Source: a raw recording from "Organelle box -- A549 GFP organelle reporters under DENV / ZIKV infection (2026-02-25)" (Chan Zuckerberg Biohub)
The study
Live human lung adenocarcinoma cells (A549), each well carrying one GFP-tagged organelle marker, were imaged in 3D every 6 h in two uninfected wells, one Dengue-infected well and one Zika-infected well per marker.

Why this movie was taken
It is one of 9 fields from Dengue well C1 with the EDC4 marker; Zika (9 fields) and uninfected (18 fields) movies share its layout and fixed contrast. It was not chosen for what it shows. Left: GFP-tagged EDC4, a P-body marker, as the archive's maximum projection, which may not span the whole cell depth; gamma 0.7, and the brightest parts can saturate. Right: label-free phase reconstructed from brightfield, one plane. 0.352 µm per pixel. Four frames, at 0, 6, 12 and 18 h after the first; filming began a few hours after virus was added, exact delay and dose not given. No channel reports which cells are infected. Cells can move, divide or detach unseen between frames. Bleaching, drift and focus are uncorrected. Fields of one well may overlap and are not independent replicates.

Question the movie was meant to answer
Do the amount and distribution of EDC4-GFP, or the shape and number of the cells, change over 18 h in a Dengue-infected well, and how does this compare with uninfected and Zika wells?

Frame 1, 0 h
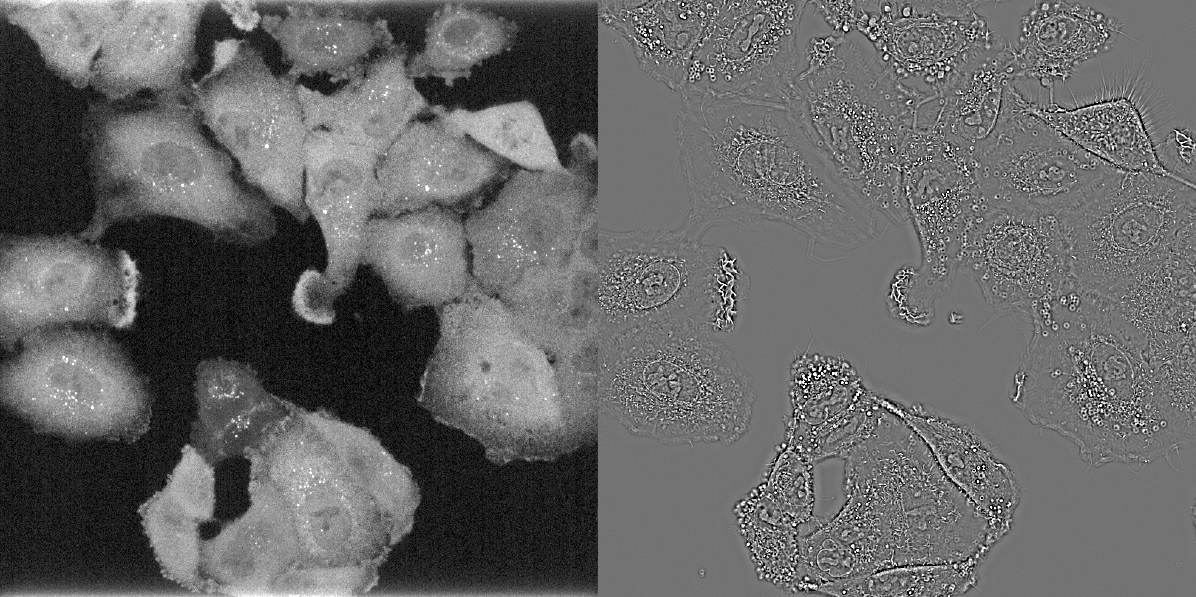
These A549 lung epithelial cells carry their mRNA-decay machinery in two pools, one dissolved in the cytoplasm and one condensed into P-bodies. EDC4 is a scaffold that helps bring the decapping enzyme DCP2 together with its activator DCP1; P-bodies also hold translationally repressed mRNAs, and they grow or dissolve as RNA supply and translation change. Dengue's positive-strand RNA genome is translated and copied in the same cytoplasm, on ER membranes. In other cell lines, flaviviruses have reduced P-body number, and their subgenomic RNA can stall the exonuclease XRN1, so EDC4 might redistribute here.

At this early stage the cells look healthy: they are spread, joined in islands around open gaps, with intact nuclei and nucleoli in phase. Most hold diffuse cytoplasmic EDC4-GFP plus bright puncta, probably P-bodies, often gathered near the nucleus. Their number already varies: the angular, bright cell with fine peripheral fibres shows almost none, while neighbours have a dozen or more. Two cells push folded ruffles into the gap; their bright EDC4 crescents are probably thick cytoplasm summed in projection rather than condensates. Nothing identifies infected cells, so this variation is the baseline, not evidence of a viral effect.

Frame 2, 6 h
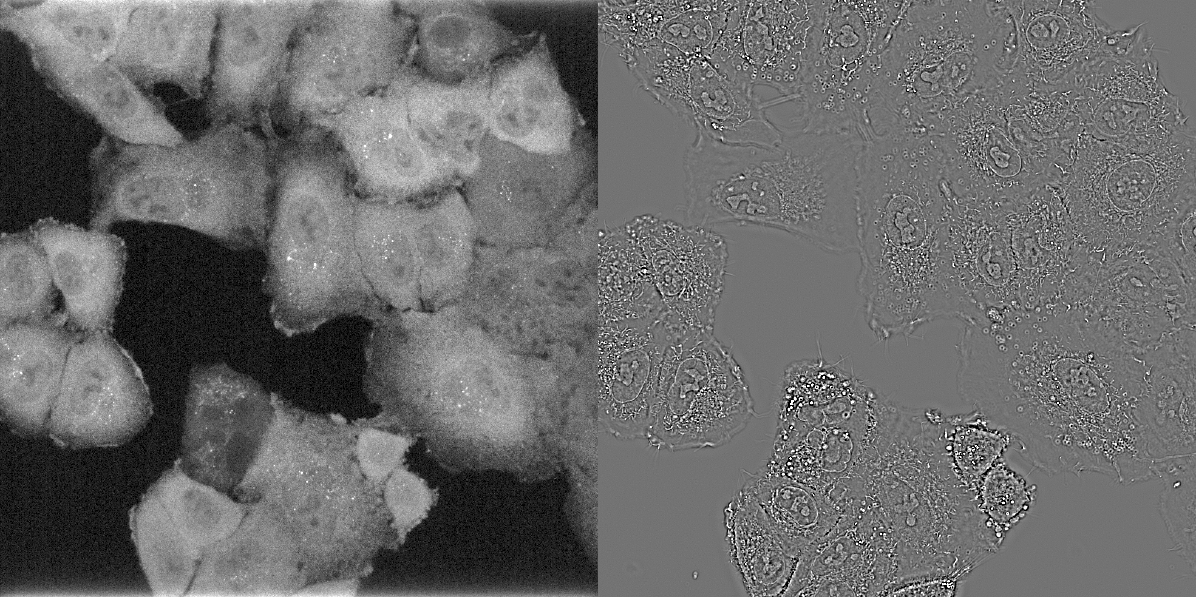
The culture is still growing and rearranging, with no visible cell damage. Each of the two cells at the left edge has been replaced by a close-set pair, another pair sits where one round cell lay beside the central gap, and two small, compact cells have replaced an elongated one on the lower island. These are probably daughters of recent divisions, although mitosis itself fell between frames. Cells along the upper side have closed most of their gaps. The large folded ruffles are gone, and a broad cell with a thin, only slightly folded leading edge borders the central gap, as expected if protrusion there is transient.

P-bodies are fewer and fainter: bright puncta per cell area fell to less than half of the first frame, while diffuse EDC4-GFP dropped only about 10%. The compact pair shows almost none, but the pair beside the gap keeps perinuclear clusters. Division may explain part of the loss, since in U2OS cells P-bodies dissolve in mitosis and daughters start with fewer than their mother had (PMC3534667). Two uninfected fields also lose bright puncta over these 6 h, so the decline does not need Dengue; focus and limited projection depth may add to it.

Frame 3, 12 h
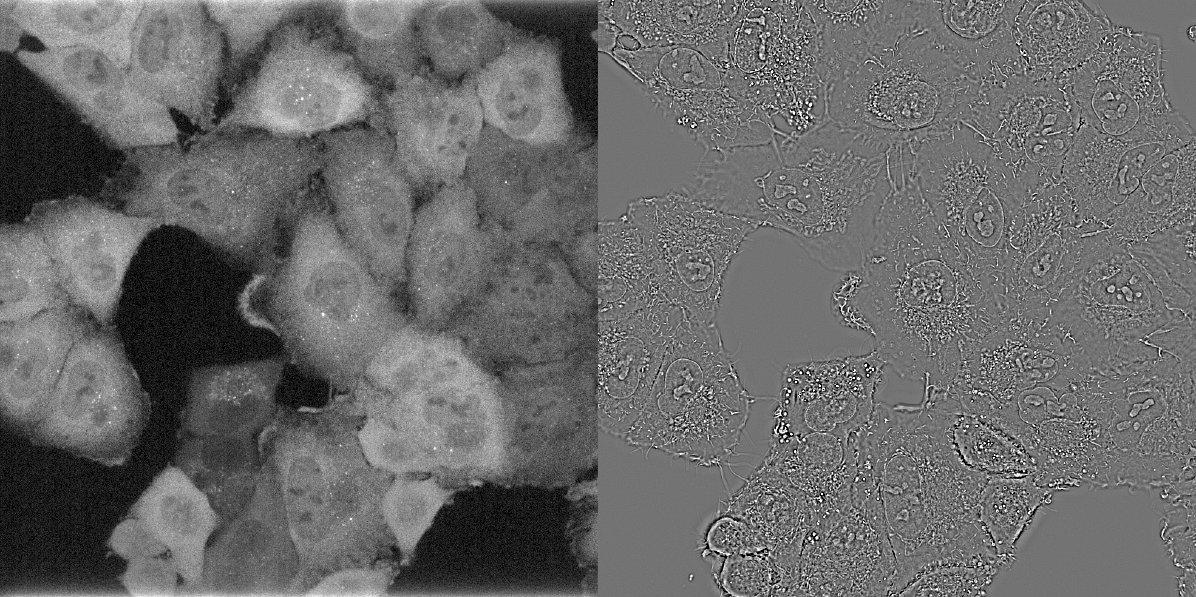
The islands are joining into a sheet as cells spread and migrate into the gaps. A left-island cell has widened its narrow contact with the cell above into a broad bridge, and the upper of two adjoining dim EDC4 cells below the central gap now meets its neighbour, leaving a small separate pocket. A curved, folded ruffle has formed at the gap edge, consistent with transient protrusion; its bright EDC4-GFP is again probably thick cytoplasm.

On the lower island, two adjoining, smooth, rounded cells have appeared, probably daughters of a recent division, although rounding from stress is not excluded. Both cells of the earlier compact pair probably remain compact: one is triangular at the sheet edge, the other an oval, sharply rimmed body pressed against or over a spread neighbour.

Bright P-bodies are scarcer still, at less than a quarter of their 0 h density, and diffuse EDC4-GFP is about 23% lower than at 0 h. Dimming alone would hide only part of the puncta. Perinuclear clusters persist in the ruffle-side cell, the upper dim cell and a bright upper cell, so loss is widespread but incomplete. Broad cells on the right show few puncta and weak diffuse EDC4, perhaps because they are thin. Uninfected fields lose puncta comparably by 12 h, so this is no specific evidence of Dengue.

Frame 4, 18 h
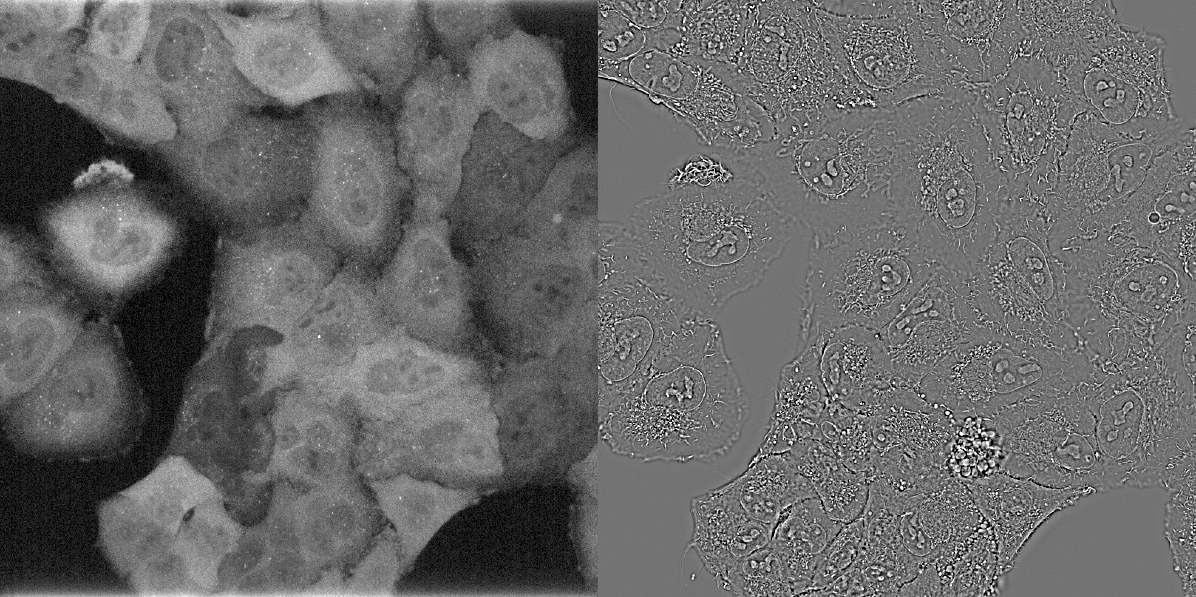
The sheet is still closing while its contacts remodel. Cells on the right of the central gap have advanced to leave a narrow channel and fill the small pocket. The left-island cell has replaced its thick bridge to the cell above with a thin skirt, which still appears to abut that cell, and carries a new folded ruffle; the earlier ruffle across the gap is gone, so protrusion remains active and transient. Two close nuclei near that earlier ruffle's cell suggest an unseen division. Flattened cells now occupy the place of the smooth, rounded pair, favouring post-division rounding over lasting stress.

A bleb-like granular cluster about 19 µm across has appeared in phase over the lower sheet, without matching EDC4. It lies where the oval, compact cell was at 12 h, so that cell may have died; its probable sister remains beside it. The link is by position only, and one example cannot implicate Dengue.

Small P-bodies persist beside several nuclei and in the dim cells now wedged among brighter neighbours, at about a fifth of their 0 h density. Diffuse EDC4-GFP has fallen about 30% since 0 h, as cells spread or the label bleaches. Uninfected fields lose as many puncta but only about 15% of diffuse signal; that difference is too small and uncorrected to assign to Dengue.

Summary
EDC4 exchanges between cytoplasm and P-bodies, where decapping factors and repressed mRNAs gather; Dengue RNA is translated and copied in the same cytoplasm. At 0 h, these A549 cells formed islands around open gaps, and many held bright, often perinuclear puncta, probably P-bodies, over diffuse EDC4-GFP. By 6 h, close-set pairs suggested unseen divisions, and bright puncta per cell area had fallen by more than half. At 12 h, islands were joining and puncta were scarcer still, although clusters persisted in several cells; a smooth, rounded pair had appeared, replaced by flattened cells at 18 h. By 18 h, cells had narrowed the central gap and filled its side pocket, and one left-hand bridge had thinned to a skirt. Puncta remained, mostly small and dim, at about a fifth of their first density. Folded ruffles came and went at free edges, so protrusion stayed active. Most cells kept intact-looking nuclei and nucleoli; one bleb-like cluster at 18 h, where a compact cell lay at 12 h, may be a dying cell.

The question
The movie answers this partly. Cell cover rose from 61% to 80% of the field and nuclei from about 24 to about 40 by eye, probably through both division and migration, without widespread rounding or loss. EDC4 stayed cytoplasmic, with persistent differences between cells. Bright puncta declined between 0 and 12 h and then levelled off; diffuse EDC4-GFP fell about 30%. Two uninfected fields also spread, lost bright puncta to a similar degree and dimmed by about 15%. The puncta loss is therefore more likely culture age, crowding, bleaching or focus than Dengue. A second Dengue field dimmed by about 14% and kept more of its puncta. Two Zika fields differed: their cover stopped rising by 6–12 h, clear vacuole-like spaces opened in many cells by 12–18 h, and bright puncta recovered to around their first density after an early dip. Cell shapes here thus resemble the uninfected fields, not Zika. Infected cells are unidentified, few fields were compared and wells are single, so a weak or late Dengue effect is not excluded.

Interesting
1. Puncta and diffuse EDC4 are uncoupled. The bright angular cell at 0 h has almost no puncta, whereas the dim lower-island cells keep them through 18 h. RNA supply or cell-cycle state may govern condensation more than EDC4-GFP level. Moderately sure of the pattern; test with full-depth stacks, DCP1A staining and a cell-cycle reporter.

2. Round, refractile granules crowd many cells at 0 h. Phase-bright spots drop by roughly half by 6–12 h, then partly return; uninfected fields lose them steadily and Zika fields gain them. Cells may be consuming lipid droplets or clearing vesicles after handling; Dengue-induced lipophagy, known elsewhere (PMC3185800), is not needed to explain the early drop. Low confidence, because phase is one plane and bright spots include other organelles. Test with lipid and lysosome dyes and matched focus.

3. Large folded ruffles form at free edges at 0, 12 and 18 h, with only low edge folds at 6 h. Uninfected cells make similar crescents, so they are not a sign of infection. They may be stalled protrusions folding back, or sites of macropinocytosis. Confident they are transient, unsure of function; test with minute-scale imaging, an actin marker and fluorescent dextran uptake.

